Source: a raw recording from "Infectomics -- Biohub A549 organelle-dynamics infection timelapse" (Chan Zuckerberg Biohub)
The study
Live human lung adenocarcinoma A549 cells carrying fluorescent reporters were imaged in 3D over time on a combined label-free and light-sheet microscope (Mantis), in three conditions: uninfected, dengue virus (MOI 5) and Zika virus (MOI 5). With these markers, 81 fields were filmed per condition, one well each. The collection is a general archive of cell and organelle dynamics during infection; this field was not chosen for what it shows and may be uneventful.

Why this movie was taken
It is one field of the Zika well. Left panel: fluorescence, green = CAAX-mScarlet (plasma membrane), magenta = H2B-IFP (nucleus). Right panel: label-free phase of the same field, a single plane. No channel reports which cells are infected. There are 11 frames, 120 min apart, from 5 h to 25 h after infection (taking the archive's 'hours post perturbation' as the first frame); 0.260 µm per pixel. Fluorescence is a projection that may not span the full cell depth, shown with gamma 0.7 and fixed contrast; the brightest parts can saturate. Bleaching, drift and focus are uncorrected. Fields of one well can overlap, so they are not independent replicates.

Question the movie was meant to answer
Do cell shape, plasma membrane, nuclei, cell number or phase texture change between 5 h and 25 h after Zika virus was added, and if so, how and when?

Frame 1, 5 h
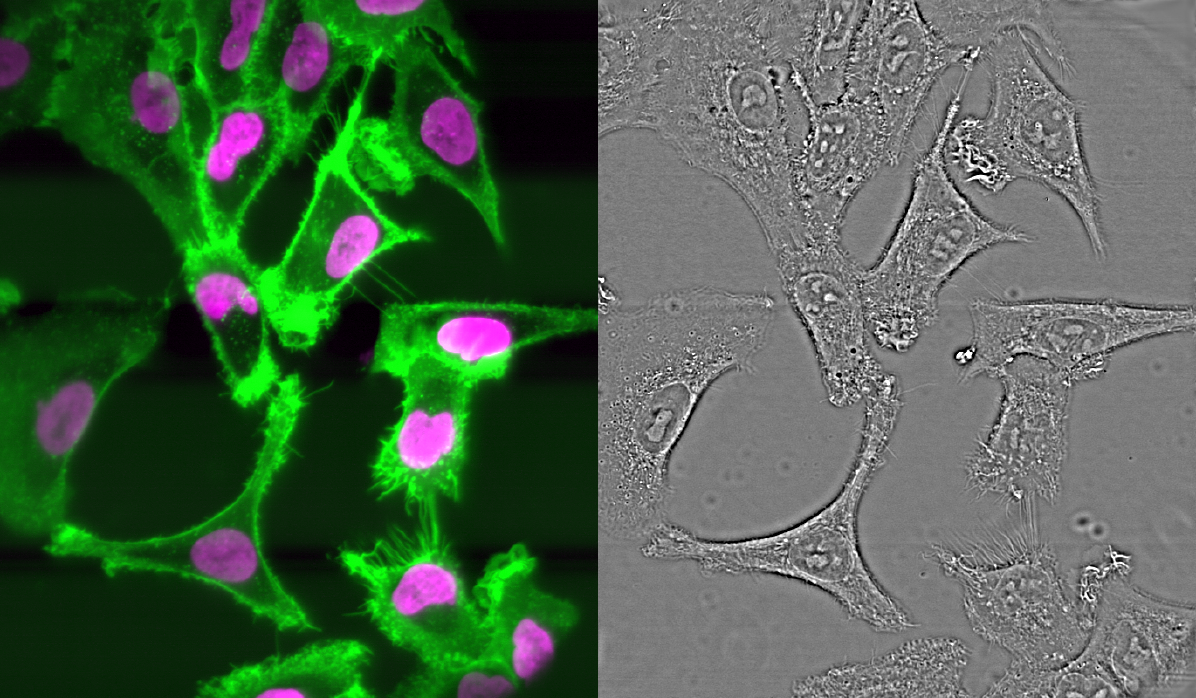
These are A549 lung carcinoma cells, epithelial in origin but motile when sparse. CAAX-mScarlet is anchored by a lipid to the inner face of the plasma membrane, so it outlines edges, protrusions and some internal vesicles; H2B-IFP marks chromatin. In other work, Zika enters by endocytosis, releases its RNA from acidified endosomes and builds replication compartments from ER membrane, usually beside the nucleus. New virus typically appears from about half a day onward, and rounding or death comes later. The movie asks whether any of this alters cell shape, membrane, nuclei or phase texture.

At 5 h the cells look viable and attached. About 17 whole or partial nuclei are in view, all interphase, with smooth chromatin and, in phase, clear nucleoli. The cells are loosely packed above and scattered below, drawn into spindles and triangles with tapering tails. Fine filopodia or retraction fibres span gaps between neighbours, and membrane-dense folds at some cell ends are probably ruffles, signs of active actin remodelling.

Several nuclei are notched or lobed. A perinuclear replication compartment could indent a nucleus, but this early, the irregular nuclei common in cancer cells are the likelier explanation. No marker identifies infected cells, so this is the baseline for each cell.

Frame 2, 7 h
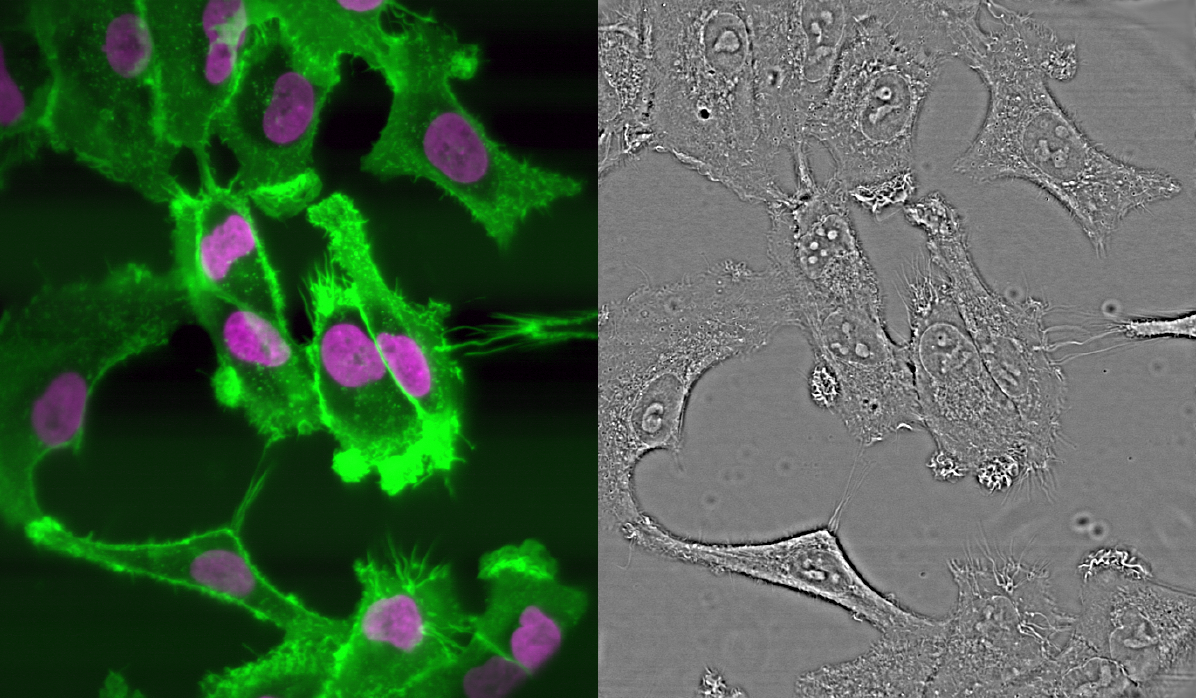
The cells are crawling and remodelling their contacts, so the main change since 5 h is motility, not visible damage. Two cells in the centre now lie side by side along a straight, CAAX-rich seam, where their two membranes are probably pressed together or overlap. Both nuclei are large and interphase, so these are more likely neighbours that met than fresh daughters, though two-hour gaps leave their identities uncertain. Folded membrane at their lower ends, also textured in phase, is probably actin-driven ruffling.

Elsewhere, the lower-left cell has pulled in its long upper arm, leaving thin strands that are probably retraction fibres. Similar strands link the central pair to a narrow process at the field edge, probably a cell pulling away. The upper-right cell has lost its tapered tail and spread.

Nucleoli remain distinct, with no mitosis, rounding or apoptotic fragmentation. H2B dims by roughly a third across the field while nuclear area holds near 260 µm², so this is probably bleaching or illumination, not flattening or a chromatin response. Fewer nuclei are in view, but cells leaving could explain that. Nothing here is specific to Zika.

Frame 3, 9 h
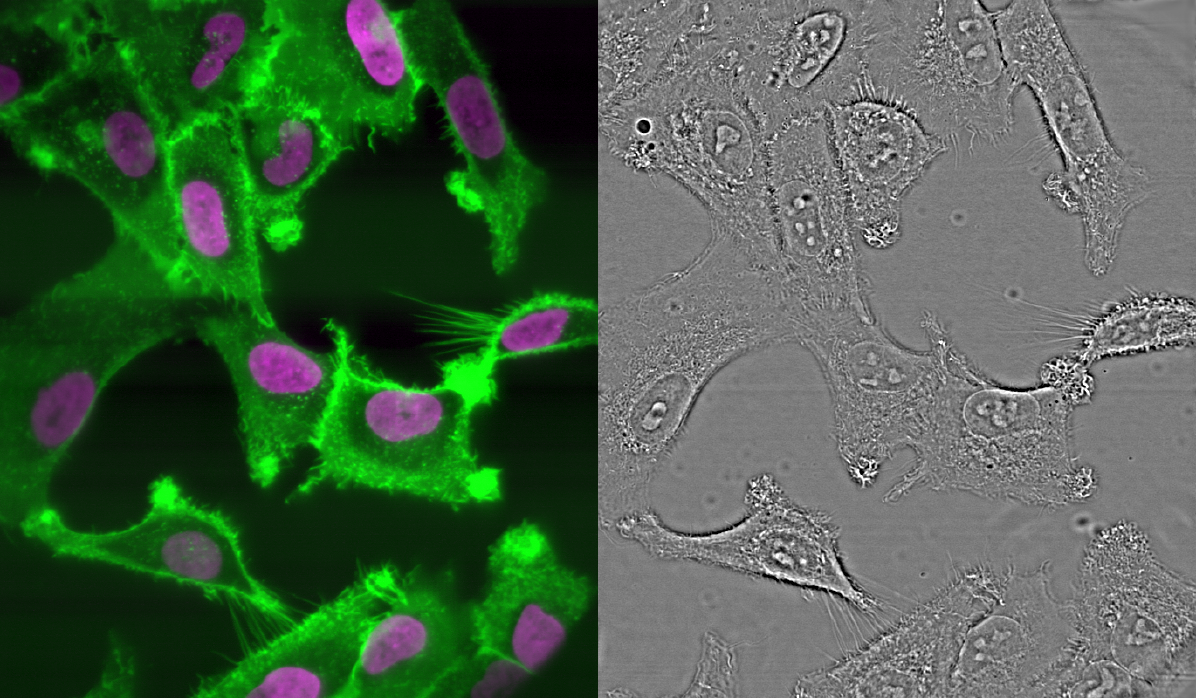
The cells are still migrating and exchanging neighbours, and the contact between the central pair has proved transient. The seam is gone and one of the two cells, probably the left one, has spread into a broad polygon, touching the left-hand neighbour and ruffling at two corners. A nucleated cell at the right edge now joins it through a membrane-dense bridge. This may be the former partner moving off, or the owner of the earlier process moving in, so my "pulling away" reading is uncertain.

The lower-left cell has shortened its tail, with retraction fibres probably marking its former attachment to the cell below. The upper-right cell has narrowed, and its nucleus has lengthened with it.

The notched nucleus above the centre appears to have smoothed, while a nearby one is now kidney-shaped. If these are the same cells, nuclear shape is changing with cell mechanics, although a perinuclear replication compartment cannot be excluded. Nuclei number about the same, with no mitosis or death visible.

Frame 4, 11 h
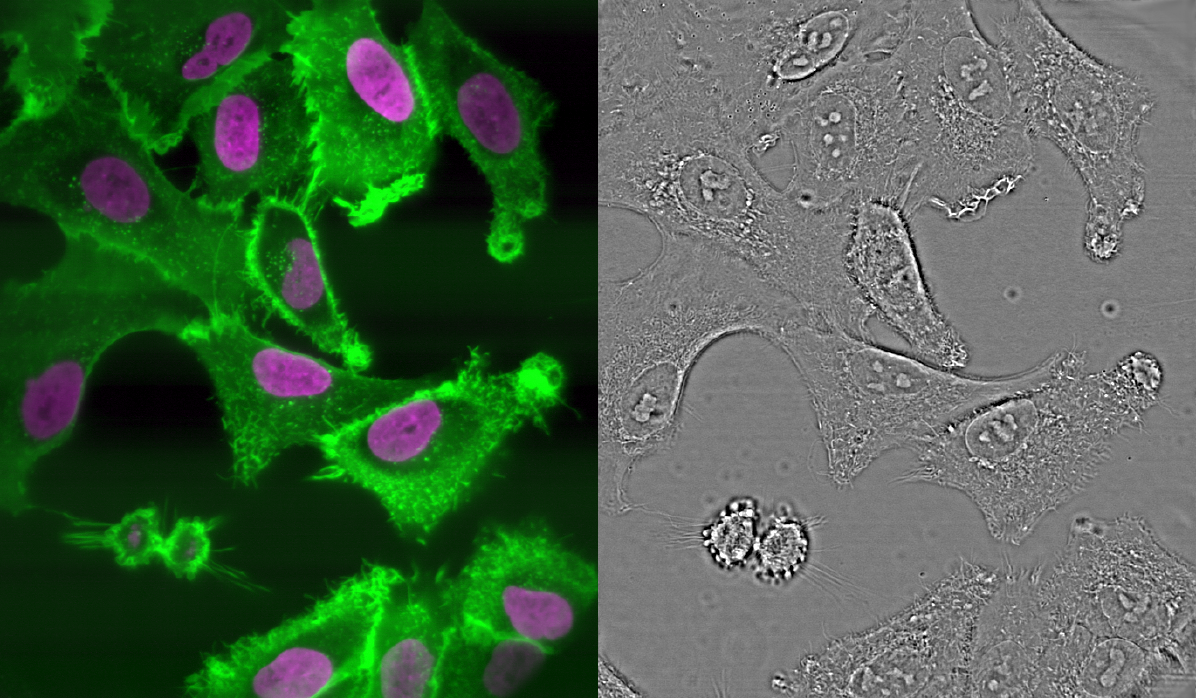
The lower-left cell appears to have divided. In its place sit two small, rounded, similar-sized cells pressed together, best read as daughters in or just after cytokinesis. CAAX-rich retraction fibres radiate from both, probably marking where the spread mother was attached. The beaded cortex in phase fits the blebbing common during division. Their H2B is weak where compact chromatin should be bright, perhaps because rounded cells rise beyond the projected depth, so apoptosis is not excluded until they respread. If this is division, that cell could complete mitosis, though its infection status is unknown.

The kidney-nucleus cell has probably crawled out between its neighbours toward the central gap, leading with a ruffle. CAAX-positive vesicles cluster in its nuclear notch, so an endosome- or Golgi-rich centrosomal region may explain the indentation without a viral compartment.

The right-edge cell has detached and left view, while its former partner still ruffles on that side. The upper cell has built a folded front with a honeycomb phase texture, probably ruffles.

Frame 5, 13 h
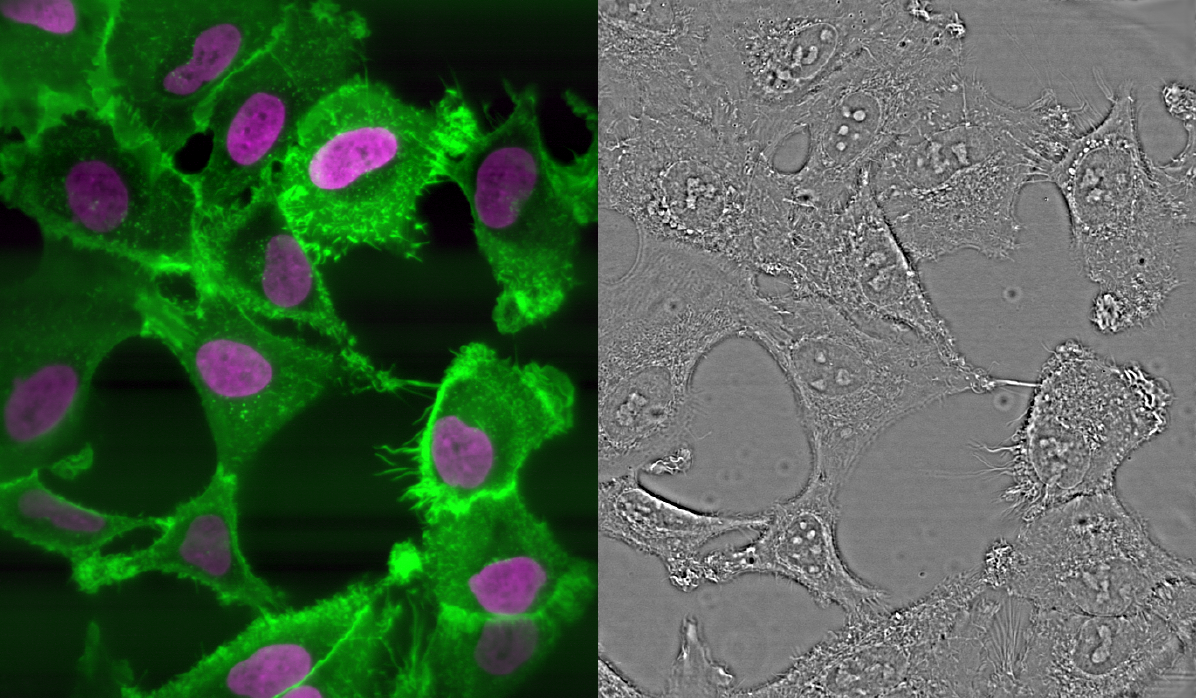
The lower-left pair has respread into two flat interphase cells, so this was a completed division, not apoptosis. Each daughter has one intact nucleus, and the right one shows clear nucleoli in phase, so nuclear envelopes have reformed and ribosome synthesis has probably resumed. They have moved apart but still touch through thin processes, and the right one has met its neighbour above. Together their nuclei again carry at least as much H2B as the mother's did at 9 h, whereas the rounded pair showed less than a fifth of it. Rounding out of the projected depth therefore explains most of the loss at 11 h, while each daughter stays dim because an already weakly labelled mother divided her histone between two nuclei.

The central cell has broken from its left neighbour and moved toward the right-hand group. Retraction fibres trail from its CAAX-rich rear, while broad folds on the opposite side are probably a ruffling front. Its nucleus has gained a notch, possibly from this repolarisation. The upper cell has spread, its nucleus turning with it, to touch the upper-right cell. That cell's nucleus has become bean-shaped, with CAAX-positive vesicles in the notch, as in the kidney-nucleus cell at 11 h.

These cells remain adherent and motile, with no recognisable Zika-specific change.

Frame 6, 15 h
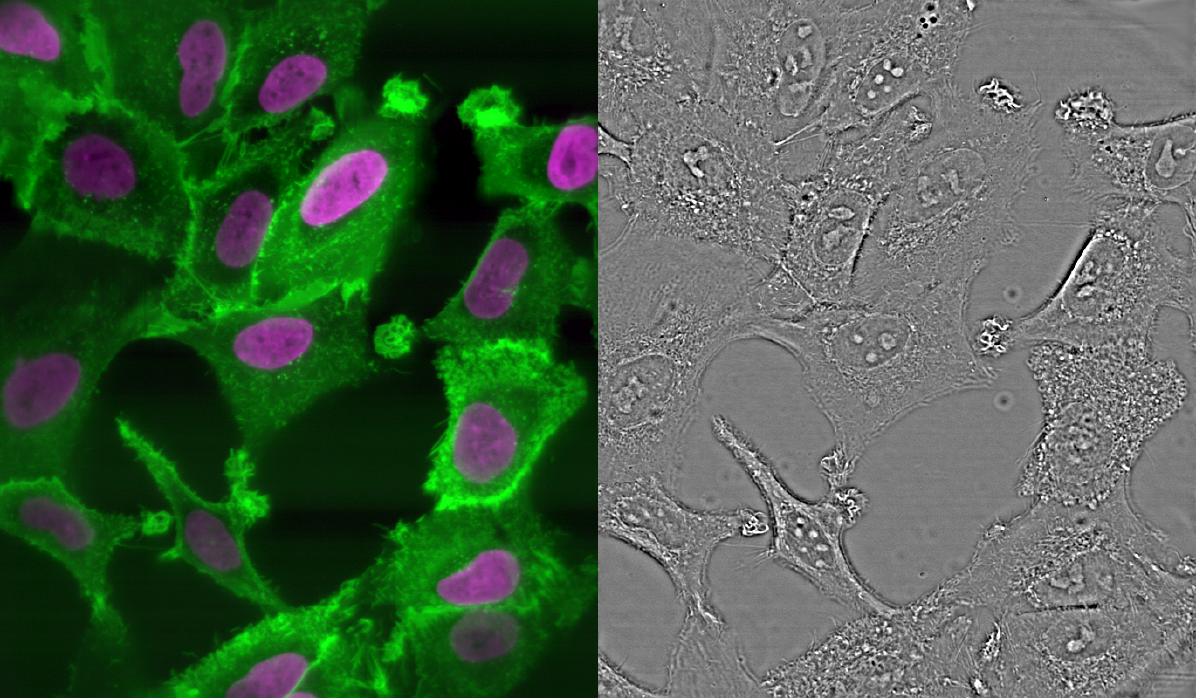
The cells are closing gaps by migration, and adhesions made two hours ago are already being exchanged. The narrow cell that had reached across the central gap has withdrawn its long tail and moved back up, while the upper cell has slid down, elongated and met both it and the cell below along CAAX-rich borders, probably overlapping or folded membranes.

The upper-right cell has moved down to touch the former central cell, which has lost its long rear retraction fibres and now carries short folds over much of its surface, as if less polarised. Its nuclear notch has largely smoothed, favouring a mechanical origin, whereas the upper-right nucleus keeps its vesicle-filled notch. A cell with strong H2B has entered from the right edge.

The daughters have lost their clear contact, and the right one has extended a long process. Compact folded tufts at several cell tips are probably ruffles, although one may be shed membrane. No large vacuoles, death or other recognisable Zika effect is visible.

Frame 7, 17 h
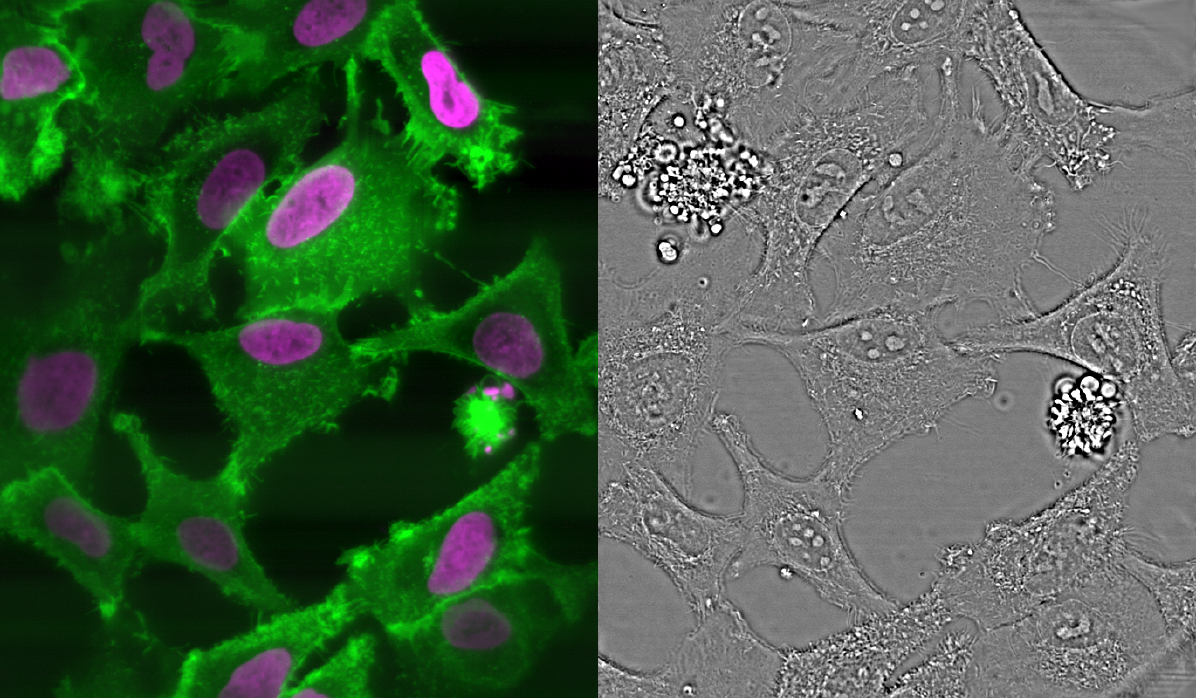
Two cells have probably died since 15 h, the first clear deaths in this field. The former central cell, with short folds over its surface at 15 h, is replaced at that spot by a compact, CAAX-dense, blebbed body with separate H2B fragments beside it, best read as apoptosis: caspase-driven contraction and nuclear breakup. Its folded surface at 15 h could have been early distress, but the large cell at the lower edge is as densely folded and remains intact, so folding alone is a poor sign. The second death, at upper left, is now a cluster of blebs in phase with no intact nucleus. Its weak CAAX and absent H2B may mean that it rose beyond the projected depth, so its mode of death is less certain.

The timing is early for Zika cytotoxicity: in A549 cultures at MOI 1, impedance began to fall with cell rounding at about 24 h (PMC9431523). A few earlier deaths at MOI 5 are plausible, but background death or imaging stress could also explain them.

Survivors keep migrating. The upper-right cell has reached across the gap with a long process to its left-hand neighbour while its nuclear notch smoothed, again favouring mechanics. The daughters have spread and touch again. The strong-H2B cell, probably the one that entered at the right edge, has elongated and still ruffles.

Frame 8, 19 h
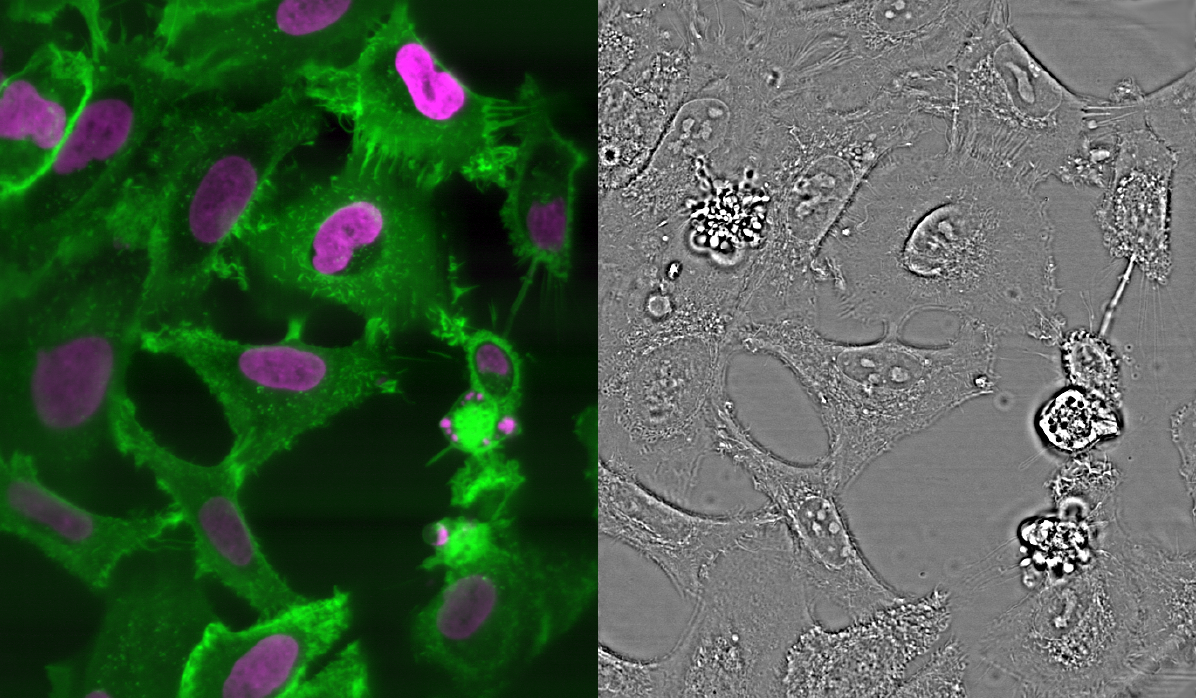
Death and probable division are now occurring side by side. The former upper-right cell appears to have divided: its triangular body and large nucleus are replaced by two cells with smaller, similarly dim nuclei, joined by a thin straight strand that is probably a stretched cytokinetic bridge. Each nucleus carries well under half the H2B of the earlier one, as expected when one chromatin pool is shared. The nuclei sit toward the strand, each with a CAAX-poor zone on the far side, a mirror arrangement fitting sisters. A shrinking cell and a newcomer joined by a tail cannot be excluded, since mitosis fell between frames.

A third cell has probably died. The lower-right cell, flat and adherent with ordinary edge ruffles at 17 h, has given way to a blebbed, CAAX-dense body with H2B fragments, again suggesting apoptosis, while its dim-nucleus neighbour survives. Its collapse within two hours gave no visible warning. The earlier bodies persist, the central one still ringed by chromatin fragments. A third death fits Zika cytotoxicity but does not prove it.

The large upper-central cell's smooth nucleus is now notched and about 30% smaller in projected area, and the strong-H2B cell has spread, with spikes at its edges that are probably retraction fibres or filopodia.

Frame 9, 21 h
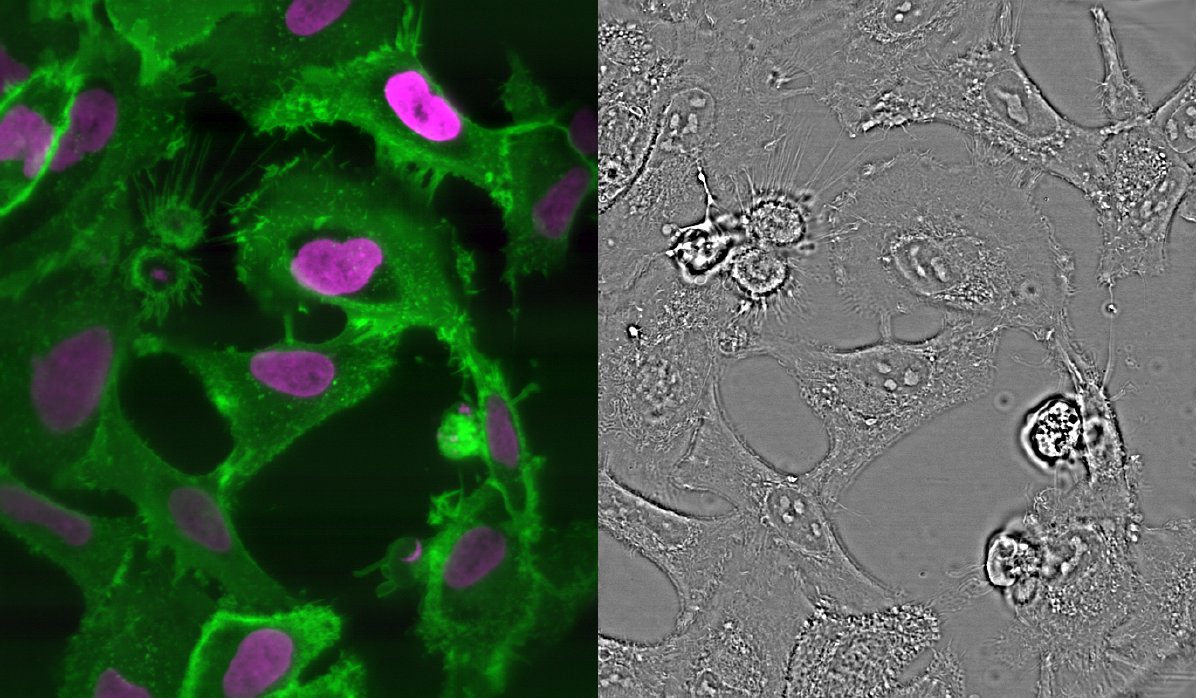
The cell at upper left of centre has probably divided, making a third division. Its spread body and single oval nucleus have given way to two equal, rounded cells pressed together, with retraction fibres radiating from where the mother was attached. They lie against the older blebbed corpse, so apoptosis stays possible until they respread. The mother's H2B was readable when flat but is now a small spot in one cell and nearly absent in the other, together under a tenth of her signal. The first rounded pair lost its H2B in the same way and regained it on flattening, so these cells have probably also risen beyond the projected depth.

The probable sisters on the right have separated. The lower one has flattened and stretched between its neighbours, the upper one has joined the strong-H2B cell, and the strand between them is now a fine thread with a bead, possibly a midbody remnant. Their nuclei carry nearly equal H2B. This fits abscission.

No new death is clear. The lower-right corpse has lost most CAAX signal, with a crescent of H2B left, perhaps late breakdown or a shift out of depth. Continued proliferation argues against uniform Zika toxicity.

